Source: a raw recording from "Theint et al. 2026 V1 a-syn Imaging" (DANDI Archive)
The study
Lewy body dementias involve alpha-synuclein aggregates in cortical neurons and impaired visual perception. The authors injected primary visual cortex (V1) of Thy1-jRGECO1a mice with alpha-synuclein pre-formed fibrils, which seed aggregates, or a control solution, and imaged the awake mice through a cranial window over the following months, to ask how the pathology affects spontaneous and visually evoked activity.

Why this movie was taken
It is one of many recordings, not chosen for its content, and may be uneventful. An awake, head-fixed mouse faces a black screen 4 months after injection; the file does not say which injection. Upper layers of V1 are imaged. The red calcium indicator jRGECO1a brightens in neurons and their processes when they fire; it does not report aggregates. Left: fluorescence, fixed contrast. Right: same field, dF/F above each pixel's 30th percentile in this clip, 0% (black) to +78% (white); faint flickering grain is photon noise. Pixels are 1.1 µm. The clip lasts 59.6 s of a longer recording (150 frames, about 0.4 s apart, each averaging 4 raw frames at 10 Hz), so fast events are blurred. Frames were rigidly aligned and smoothed; motion in depth remains and bleaching is uncorrected.

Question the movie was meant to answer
Without a visual stimulus, which cells or areas change in brightness, when, and are the changes separate or shared?

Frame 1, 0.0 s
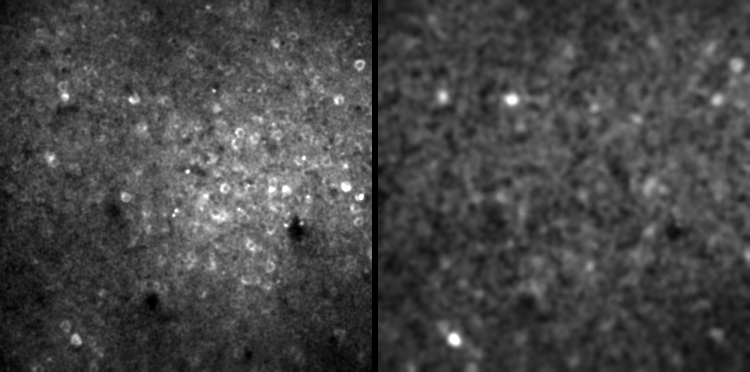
Layer 2/3 of V1 is probably the tissue here: excitatory, mostly pyramidal, neurons embedded in a felt of dendrites and axons, the neuropil. jRGECO1a carries a nuclear export signal (PMC6181368), so many somata appear as rings against the diffuse neuropil glow. The dark gaps are probably blood vessels, which hold no indicator. The tiny intense dots are probably indicator accumulated in lysosomes, where it responds less to calcium (PMC4846379), so their brightness is not evidence of firing.

When a neuron spikes, calcium enters through voltage-gated channels, binds the indicator and is pumped out. In Thy1-jRGECO1a mice the signal in V1 halves within about 0.1 to 0.2 s (PMC6181368), so one frame can hold much of a rise and fall. In other work, fibril seeding raised spontaneous activity and synchrony in somatosensory cortex (PMC8643497), but this clip cannot show aggregates or which injection was given.

At this moment two well-separated somata, one lower left and one in the upper field, stand far above baseline, and a few others are raised more weakly, so these cells have probably just fired. The neuropil is also up, by about 20 to 25% in every part of the field. Fresh, unbleached indicator may explain part of that, and shared synaptic and axonal activity probably the rest.

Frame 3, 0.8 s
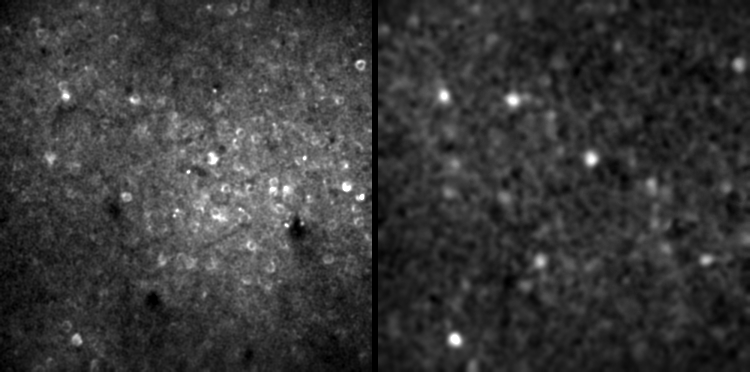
Individual neurons fire at different times while the shared neuropil signal starts to fall. A mid-field soma rises in steps from baseline at 0.0 s through 0.4 s and is among the strongest by 0.8 s, so it probably fired a short burst whose calcium entry outpaced extrusion. The two neurons active at the start peak at 0.4 s and stay high; with an indicator that decays this fast, that suggests continued spiking. A third, left of the upper one, climbs further. Another soma, above the centre, peaks at 0.4 s and is nearly gone by 0.8 s, as one short burst would be.

The neuropil drops everywhere at 0.8 s, most in the upper right. The brightest puncta, the vessel edges and the standing rings stay as sharp as before, so a shift of the brain in depth is unlikely to be the cause. The fall is better read as shared synaptic and axonal activity ending, on top of some early bleaching. Two weaker somata lower down rise at 0.8 s as the neuropil falls, so they probably fired on their own.

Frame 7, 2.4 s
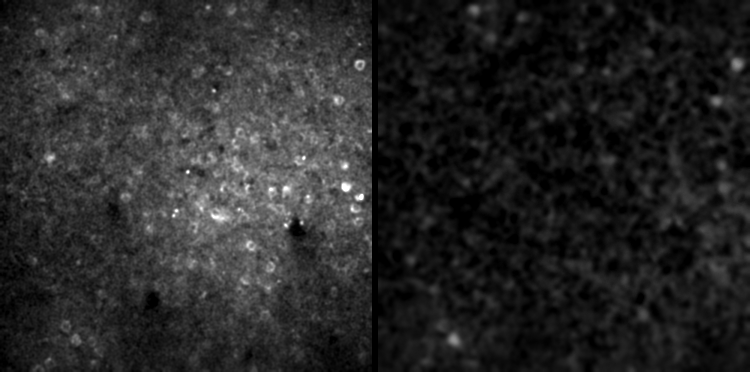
The neurons that had been active fall quiet at different rates, and other cells take over. The two upper-left somata and the lower-left one lose most of their signal in a single frame at 1.2 s, as expected once spiking stops and calcium is pumped out. The mid-field neuron holds its peak through 1.2 s and is down by 1.6 s.

At 1.6 s a new scattered set appears, led by two somata in the right half. The one near the right edge surrounds a steadily bright punctum; its body fills at 1.6 s, stays up at 2.0 s and has faded around the punctum by 2.4 s, so it probably fired a brief burst. The lower-left soma makes a weaker return at 2.4 s, probably from a few more spikes.

The neuropil loses most of its opening rise by 1.2 s and drifts down to 2.4 s in all regions, while vessels and standing rings keep their sharpness. That favours a shared lull in synaptic and axonal activity rather than refocusing.

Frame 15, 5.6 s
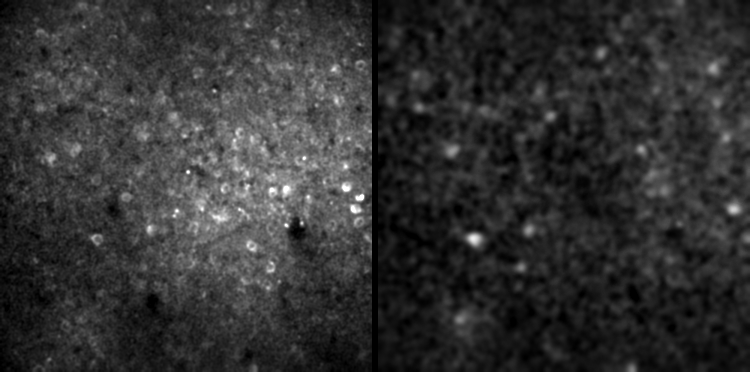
Neurons keep firing in small, changing sets, and the strongest response so far in the upper field comes at 4.8 s. That upper-middle soma is already a dim ring, doubles its fluorescence at 4.8 s, is less than half as raised at 5.2 s and is back near baseline at 5.6 s, with its ring visible throughout. This is what a short, strong burst followed by calcium clearance should look like.

At 2.8 s two somata right of centre light up together. One fades quickly; the other peaks at 3.2 s and is gone by 4.0 s, so any shared input did not hold them together. The upper-left neuron active at the start fires again at 3.2 s. Smaller sets follow at 4.4 and 4.8 s. At 5.2 s a neuron below and right of centre is strongest, then drops to baseline with its ring in view, and a lower-left soma rises from 5.2 to 5.6 s.

The neuropil, low at 4.8 s, rises to about 11% by 5.6 s, with the right side highest. Puncta and vessel edges do not change with it, so modest shared activity is the likelier source.

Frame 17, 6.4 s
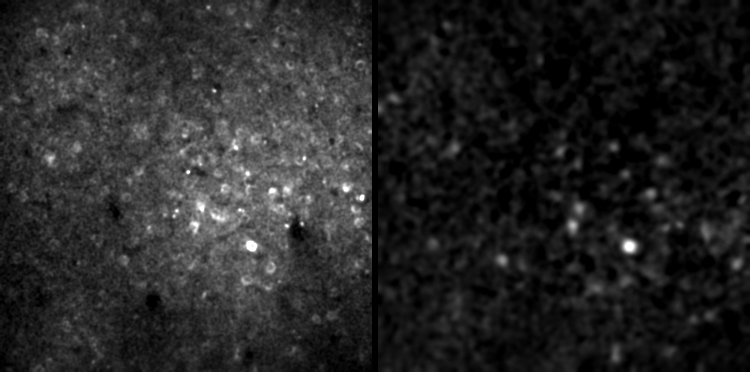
One neuron below and right of centre fires strongly while most of the field stays quiet. Its soma is a modest ring at baseline at 5.6 s, then far above baseline at 6.0 s and equally so at 6.4 s. Because the indicator would lose most of its signal within one frame if spiking stopped, this plateau suggests the cell keeps firing across both frames. Its dark nuclear centre is lost, probably because out-of-focus cytoplasmic light and display saturation fill it in.

Another soma, right of centre, peaks at 6.0 s and is mostly down by 6.4 s, a briefer response. Two adjacent somata nearer the centre brighten gradually across both frames, perhaps from shared input.

The lower-left soma active at 5.6 s falls sharply at 6.0 s but leaves a faint ring, so calcium clearance after a short burst fits. The neuropil settles back toward baseline, most in the upper field, with vessels and standing rings still sharp, so shared activity is ebbing.

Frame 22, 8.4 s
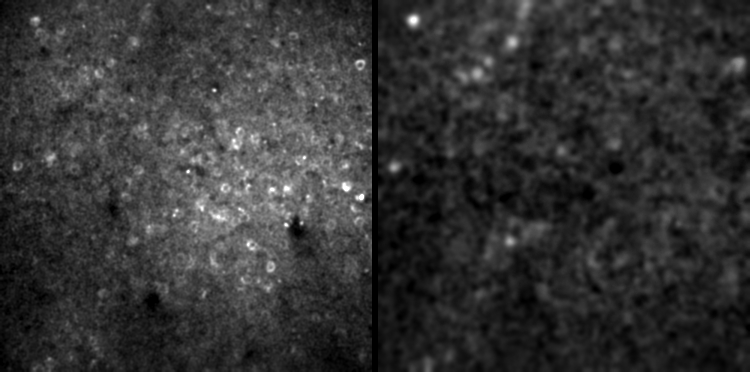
The strong burst ends, and after a near-silent moment different neurons take over. The cell below and right of centre falls from 6.8 to 7.2 s but keeps its ring and regains its dark nuclear centre, as expected when calcium is cleared.

At 7.2 s several separated somata rise briefly, led by one in the lower right that already showed a dim ring at 6.8 s and keeps one at 7.6 s, so it probably fired. A soma left of centre builds from 6.8 to 8.0 s. At the upper right edge, a ring already visible at 7.6 s brightens at 8.0 s.

A far upper-left soma strengthens through 8.4 s, when several upper-field neighbours join it. A thin bright segment appears beyond one of these somata as the soma peaks, so it may be an active dendrite. The neuropil climbs from near baseline at 7.6 s to about 12% at 8.4 s, strongest in the upper field. Vessel edges and puncta hold their sharpness, so the rise is probably shared synaptic and axonal activity with an upper-field bias.

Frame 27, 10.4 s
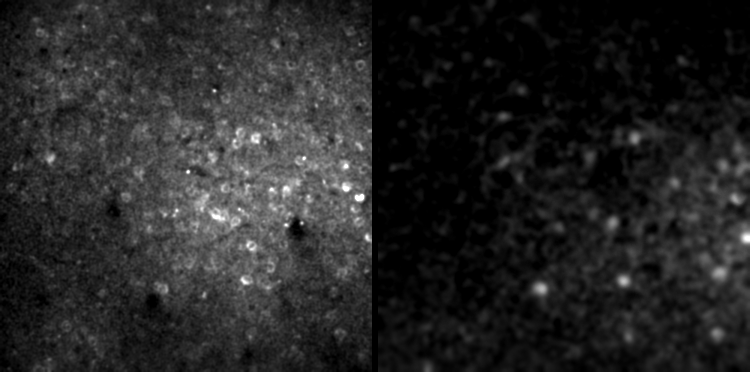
Several separated neurons reach high calcium together over one of the clearest field-wide neuropil rises. The far upper-left soma's neighbour rises at 8.8 s, doubles its fluorescence at 9.2 s, is halved at 9.6 s and near baseline at 10.0 s, so it probably fired a burst lasting about a second. About a dozen other sites are up at 9.2 s, including two right of centre that peak only then. An upper soma left of centre stays raised from 9.2 to 10.0 s, suggesting repeated spiking. An adjacent lower-right pair is up from 8.8 s, but the two peak in different frames, so shared input would not explain everything.

The neuropil is 12 to 22% up from 8.8 to 9.6 s. Standing rings and vessels stay sharp, and the puncta do not brighten with it, so this is probably shared activity, as neuropil in V1 is known to be coherent over at least 200 µm (PMC5519560).

At 10.4 s the signal has gone from the upper left but persists at 12 to 14% toward the right edge and lower right, where several somata are also active. Activity therefore seems to end at different times across the field.

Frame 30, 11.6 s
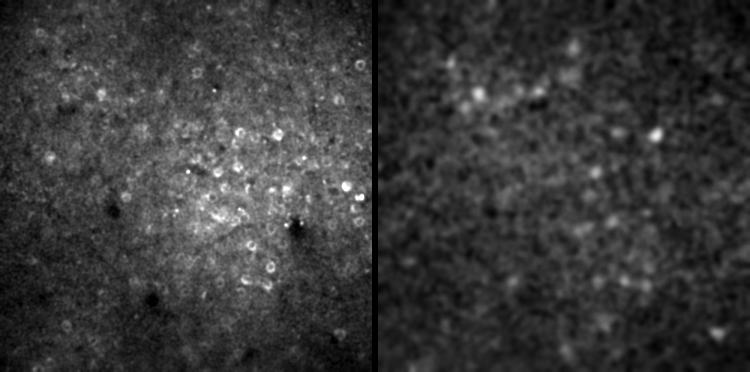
Most neurons fall nearly quiet at 10.8 s, then scattered cells become active again as the neuropil rises. The right-side signal that outlasted the rest is gone by 10.8 s, so the whole field is briefly silent together.

One neuron below and right of centre probably fires a short burst: its ring is already visible, brightens at 11.2 s and persists near baseline at 11.6 s. An upper-left soma is raised at 11.2 and 11.6 s, joined by weaker neighbours, perhaps through shared input. Another, right of centre, jumps from baseline to one of the strongest signals at 11.6 s. Its outline is faint at 11.2 s, as expected of a cell with low resting fluorescence, so firing explains it.

The neuropil climbs in two steps, from about 2% to 9% and then 14%, in every part of the field. Vessel edges, puncta and standing rings do not change, so shared synaptic and axonal activity is the better explanation.

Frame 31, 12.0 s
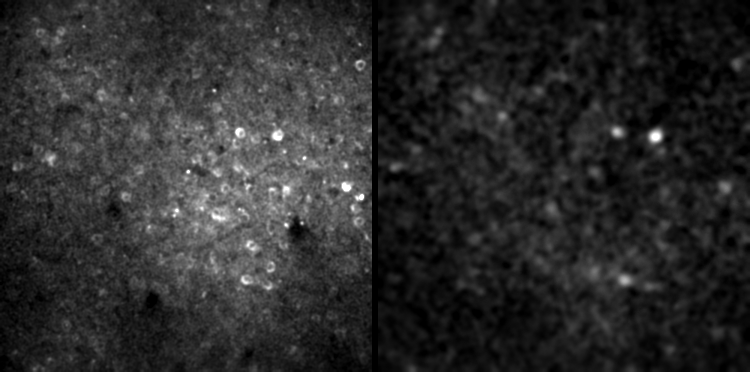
Two neighbouring neurons right of centre now dominate as the rest of the field quietens. The one that became bright at 11.6 s strengthens further, so it probably keeps spiking, because the indicator would otherwise have lost most of its signal. The soma to its left, already a clear ring, also rises above its weaker earlier level. Shared input could link them, but one staggered pair is weak evidence.

The upper-left soma drops most of the way to baseline and its weaker neighbours fade, consistent with calcium clearance. A lower soma rises again after smaller responses at 10.4 and 11.2 s.

The neuropil loses about half of its widespread rise within one frame. The vessels and standing rings are as sharp as before, and clearance is fast enough to allow such a fall, so a shared episode of activity at 11.6 s is probably ending.

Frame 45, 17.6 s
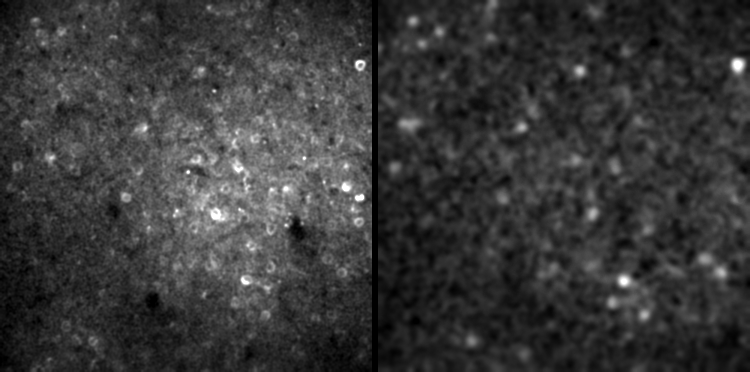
Neurons keep firing mostly in turn, and several repeat. The upper-right-edge neuron is active in nearly every frame from 12.4 to 14.0 s, is quiet from 14.4 to 16.4 s and is high again from 16.8 to 17.6 s. Its ring stays visible throughout, so these are two separate bouts of spiking.

Other strong responses follow one another. An upper-middle soma is high at 14.4 and 14.8 s and gone by 15.6 s. A lower-left soma beside a vessel rises at 14.8 s, is the strongest cell at 15.2 s, is halved at 15.6 s and back to a faint ring at 16.0 s, a clean burst followed by clearance. The far upper-left neuron that fired at 9.2 s fires again at 15.6 s, and the right-of-centre neuron active at 12.0 s does so at 16.4 s.

At 12.8 s almost everything but the edge neuron is silent. By 17.6 s a dozen scattered somata are raised over a neuropil rise of about 14% in all regions. The field's fine structure stays in focus, so shared input is the likelier cause, although the individual cells reach their peaks in different frames.

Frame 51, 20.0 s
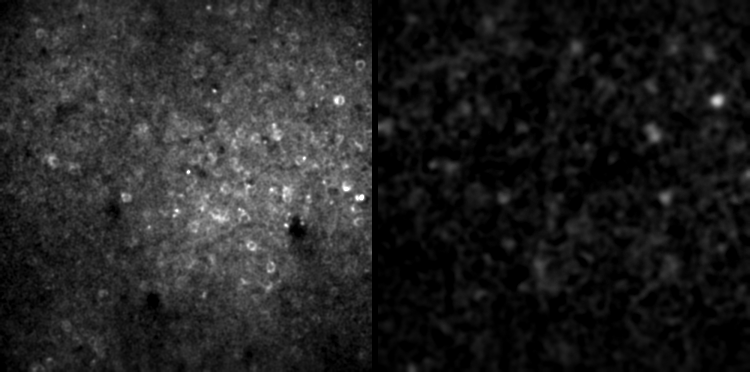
Neurons still fire in a changing relay, ending with one strong response near the upper right edge. The edge neuron active at 17.6 s falls sharply by 18.0 s but keeps its ring, so calcium clearance is likely; it rises modestly again around 18.8 s. Most of the 17.6 s group fades at 18.0 s as the neuropil falls by about 6%, but a far upper-left soma goes on to peak at 18.0 and 18.4 s, so cells leave that episode at different times.

At 18.8 s two separated somata, left and right of centre in the upper field, brighten together. The left one remains raised at 19.2 s and the right one mostly drops, so one coincidence is weak evidence for shared input.

The neuron below the edge cell jumps from baseline at 19.2 s, peaks as a filled body at 19.6 s and shows a dimmer ring at 20.0 s. That sequence suggests a burst of about a second with clearance under way. The neuropil falls evenly across the field at 20.0 s, without loss of sharpness, so shared activity has ebbed.

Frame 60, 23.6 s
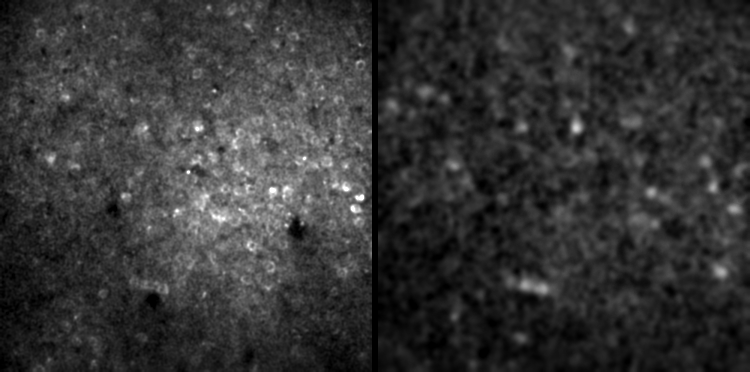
Neurons continue their relay around a deep shared lull. An upper-middle soma is raised at 20.8 and 21.2 s and again at 23.6 s, so separate bursts are likely. Two lower somata also fire at 20.8 s, and one right of centre peaks at 21.2 s and is halved at 21.6 s with its ring still visible. The upper-right-edge neuron peaks at 21.6 s and is near baseline by 22.0 s, adding another bout. The neuron that peaked at 19.6 s has decayed to a faint ring at 20.4 s, consistent with calcium clearance.

At 22.0 to 22.4 s nearly everything but two top somata goes quiet, and the neuropil then recovers to about 12% by 23.6 s in all regions. Focus is steady, so synaptic and axonal activity probably fell and returned together. The strongest single response comes at 23.2 s, when a soma near the upper right edge rises well above its surroundings for about a frame.

The streak beside a lower-left vessel is about 40 µm long and brightens at 23.2 and 23.6 s with the soma at its end. Its neighbours are not smeared, so it is probably that neuron's dendrite, active with the cell body.

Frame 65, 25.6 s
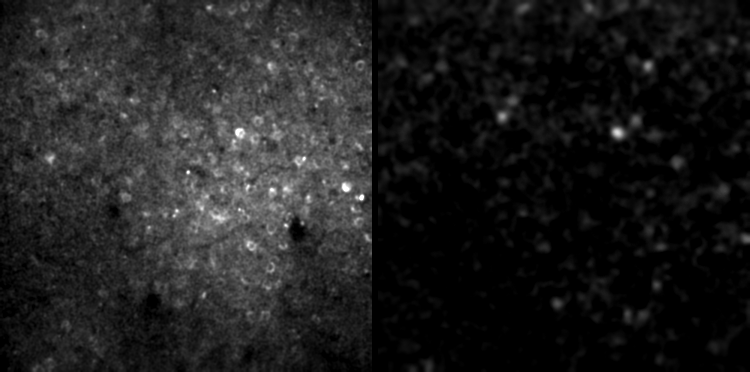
Neurons keep relaying brief activity, and the interval ends with one strong response above and right of centre. That soma is only modestly raised at 25.2 s, with its ring in view, then becomes a bright filled body at 25.6 s as its surroundings dim, so it probably fired a burst. Its upper-right neighbour is up earlier, at 24.8 and 25.2 s, and is fading by 25.6 s, so any shared input did not make them peak together.

The upper-middle neuron that peaked at 23.6 s fades by 24.8 s, consistent with calcium clearance. In the lower left, one soma is high at 24.0 and 24.4 s. The vessel-side neuron, at baseline at 24.0 s, rises again at 24.4 and 24.8 s and is silent by 25.2 s. The streak went dark with it at 24.0 s but does not return with this second event, so if it is the cell's dendrite, the dendrite was engaged only the first time. A far upper-left soma peaks at 24.4 s.

The neuropil, raised by 12 to 13% at 24.4 to 24.8 s, falls over two frames, first in the lower field and then nearly everywhere by 25.6 s. Vessel contrast does not change, so a fading episode of shared activity is more likely than a depth shift.

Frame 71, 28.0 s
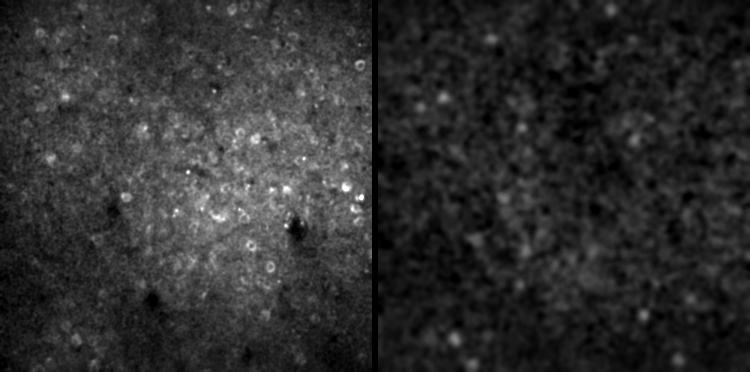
Neurons again fire briefly and mostly in turn. The neuron above and right of centre falls through 26.0 s to near baseline at 26.4 s while its ring remains, supporting calcium clearance after a burst. Its upper-right neighbour rises again at 26.4 s with its ring already in view, so renewed spiking is likely. An upper-right soma is bright for one frame at 26.8 s, probably a very short burst. The upper-right-edge neuron adds another short bout at 27.6 s.

At 27.6 s a lower-right and a bottom-left soma peak together, and both are less than half as raised by 28.0 s. The lower-right cell shows a dim ring before and after, so it fired rather than came into focus; shared input is possible for one such coincidence. An upper-left soma stays weakly raised from 27.2 to 28.0 s, suggesting repeated spikes.

The neuropil recovers first in the upper field, at 26.0 to 26.4 s, and is even across the field at about 9 to 12% by 28.0 s. The vessels and standing rings keep their sharpness, so activity may have built up in the upper field first and spread over about two seconds.

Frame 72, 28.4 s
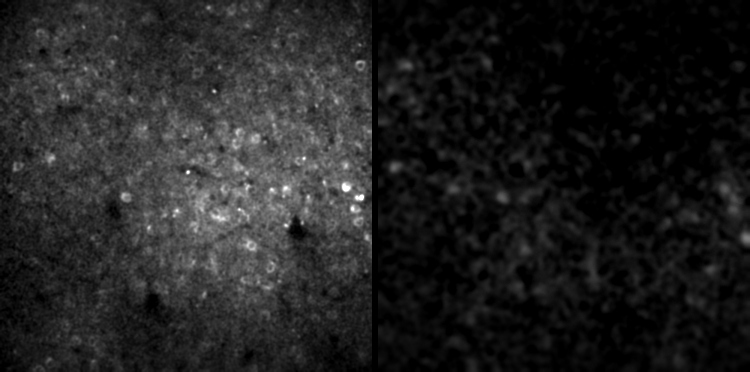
Most neurons and the neuropil fall close to baseline within one frame, a shared quietening. The neuropil drops from about 11% everywhere to near zero in the upper-middle and upper-right field, keeping 4 to 5% on the left and lower down, so activity ends unevenly across the field. The vessel edges, bright puncta and standing rings are as sharp as in the previous frame, which argues against the brain moving in depth.

A fall this fast is compatible with calcium being cleared, because jRGECO1a in these mice loses half its signal in about 0.1 to 0.2 s (PMC6181368). The upper-left soma raised since 27.2 s and the bottom-left one fade as expected once spiking stops.

No neuron fires strongly. A soma at the far left edge shows the only clear local rise, about a quarter above its surroundings, which may be a few spikes.

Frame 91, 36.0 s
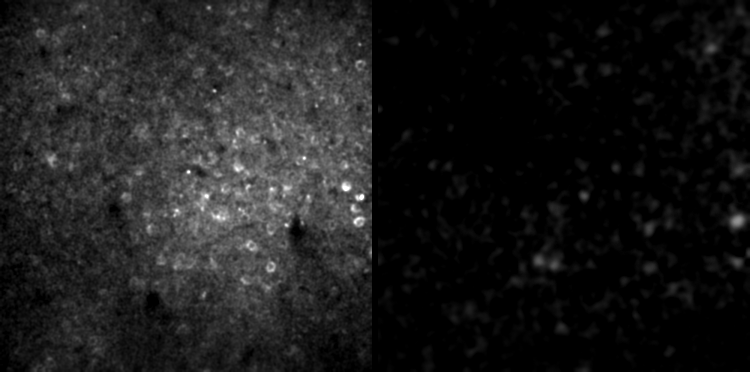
Neurons continue their relay across a long stretch of low shared activity. The neuropil reaches its lowest level so far at 28.8 to 29.2 s, recovers slightly at 30.0 to 30.4 s, dips again at 31.2 s, builds mainly in the upper field through 34.0 s and is nearly flat again by 35.6 s. Vessels and puncta stay sharp across these changes, so they probably follow synaptic and axonal activity.

Two neurons respond most strongly. The first, just right of centre, is a bright filled body at 32.0 s, fades over two frames, flickers up at 33.2 s and is near baseline at 33.6 s with its outline still visible, so it probably fired twice. The second, at the far left, builds at 34.4 s, peaks at 34.8 s and is gone by 35.2 s. Its ring emerges beside a steadily bright structure that stays in view afterwards, so the firing soma is hardly visible at rest; the quick loss fits calcium clearance.

Several weaker somata rise around 34.8 s, including two in the lower left. The right-edge neuron brightens at 36.0 s with its ring visible in the frames before, so it probably fired.

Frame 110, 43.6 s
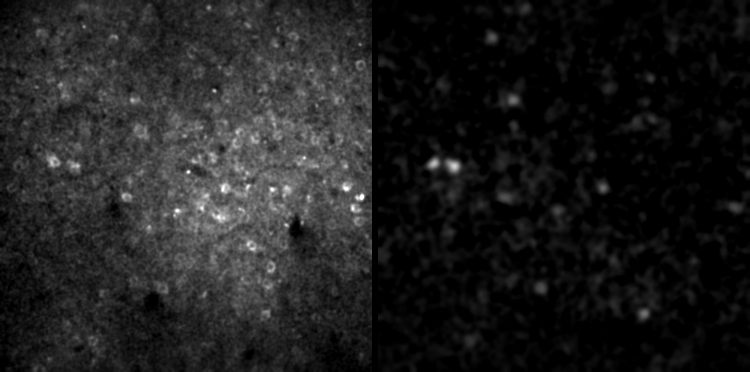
The neurons pass through quiet spells broken by small groups firing together. At 36.4 and 36.8 s the lower-left vessel-side neuron is active again. At 37.6 s about half a dozen separated somata rise together, most of them in the centre and right, while the neuropil is close to baseline; all are down one frame later. Shared input to a few cells, without a broad rise, would fit.

At 38.4 s the neuropil is at a low, and the neuron just right of centre, active at 32.0 s, brightens again. It is low by 39.2 s and only weakly raised from 39.6 to 41.2 s.

At 42.4 s a soma above and right of centre becomes a bright filled body for one frame, with weaker cells around it, as the neuropil rises across the field from 42.0 to 43.2 s. Fine structure stays in focus, so shared activity, perhaps linked to arousal or movement, is likely. At 43.6 s two adjacent far-left somata dominate. The left one is probably the neuron that fired at 34.8 s; its neighbour is already raised at 43.2 s, so they do not start together.

The right-edge soma bright at 36.0 s keeps a dim ring through 37.2 s, as expected after a short burst.

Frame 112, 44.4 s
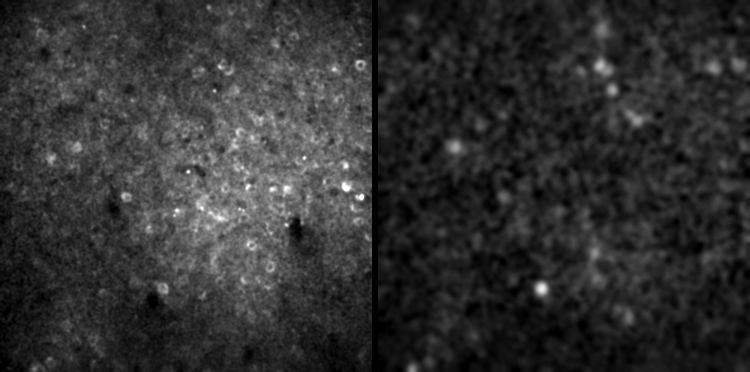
The lower-left neuron beside the vessel fires its strongest burst yet over a rising background. Its ring is faintly in view at 43.6 s, doubles in brightness at 44.0 s and is half as raised at 44.4 s, close to the time course of its burst at 15.2 s, so the cell probably has a repeatable burst response. The upper-right-edge neuron, also visible beforehand, peaks at 44.0 s and falls by 44.4 s with its ring intact, adding another short bout.

The far-left pair drops by 44.0 s, consistent with calcium clearance, and a lower soma right of the vessel rises at 44.0 s as it did at 43.2 s.

The neuropil rises across the whole field in two steps, from about 1% at 43.6 s to 10 to 13% at 44.4 s, and several upper-middle somata brighten with it. Standing rings, puncta and vessel edges do not lose sharpness, so a shared episode of synaptic and axonal activity is the likelier cause.

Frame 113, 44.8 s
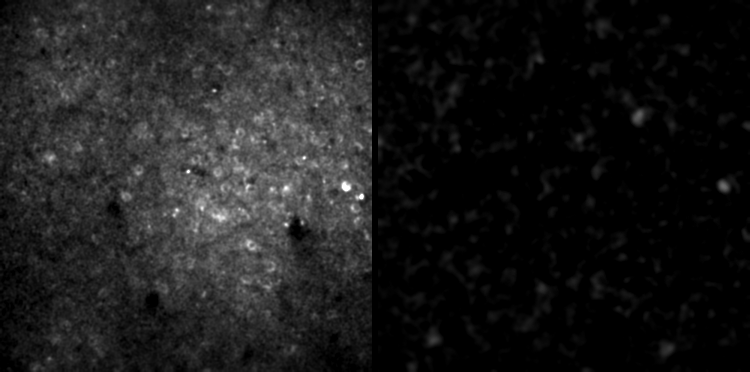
Most neurons and the neuropil lose their raised signal within one frame, so the shared episode of 44.0 to 44.4 s ends abruptly. The field loses about 12% of its fluorescence, in all regions alike, erasing a rise that took two frames to build. Calcium clearance is fast enough for this: jRGECO1a in these mice loses half its signal in about 0.1 to 0.2 s (PMC6181368), well within one frame. Puncta, vessel edges and standing rings remain sharp. Some small movement cannot be excluded, because the fine pattern changes slightly more than usual between these two frames.

The lower-left neuron beside the vessel falls from half its peak almost to baseline but leaves a faint ring, repeating the decay of its burst at 15.2 s. The upper-right-edge neuron also keeps a dim ring near baseline.

Only a soma above and right of centre stays weakly raised, as it was at 44.4 s, which suggests a few more spikes. The steadily bright right-edge cell changes little.

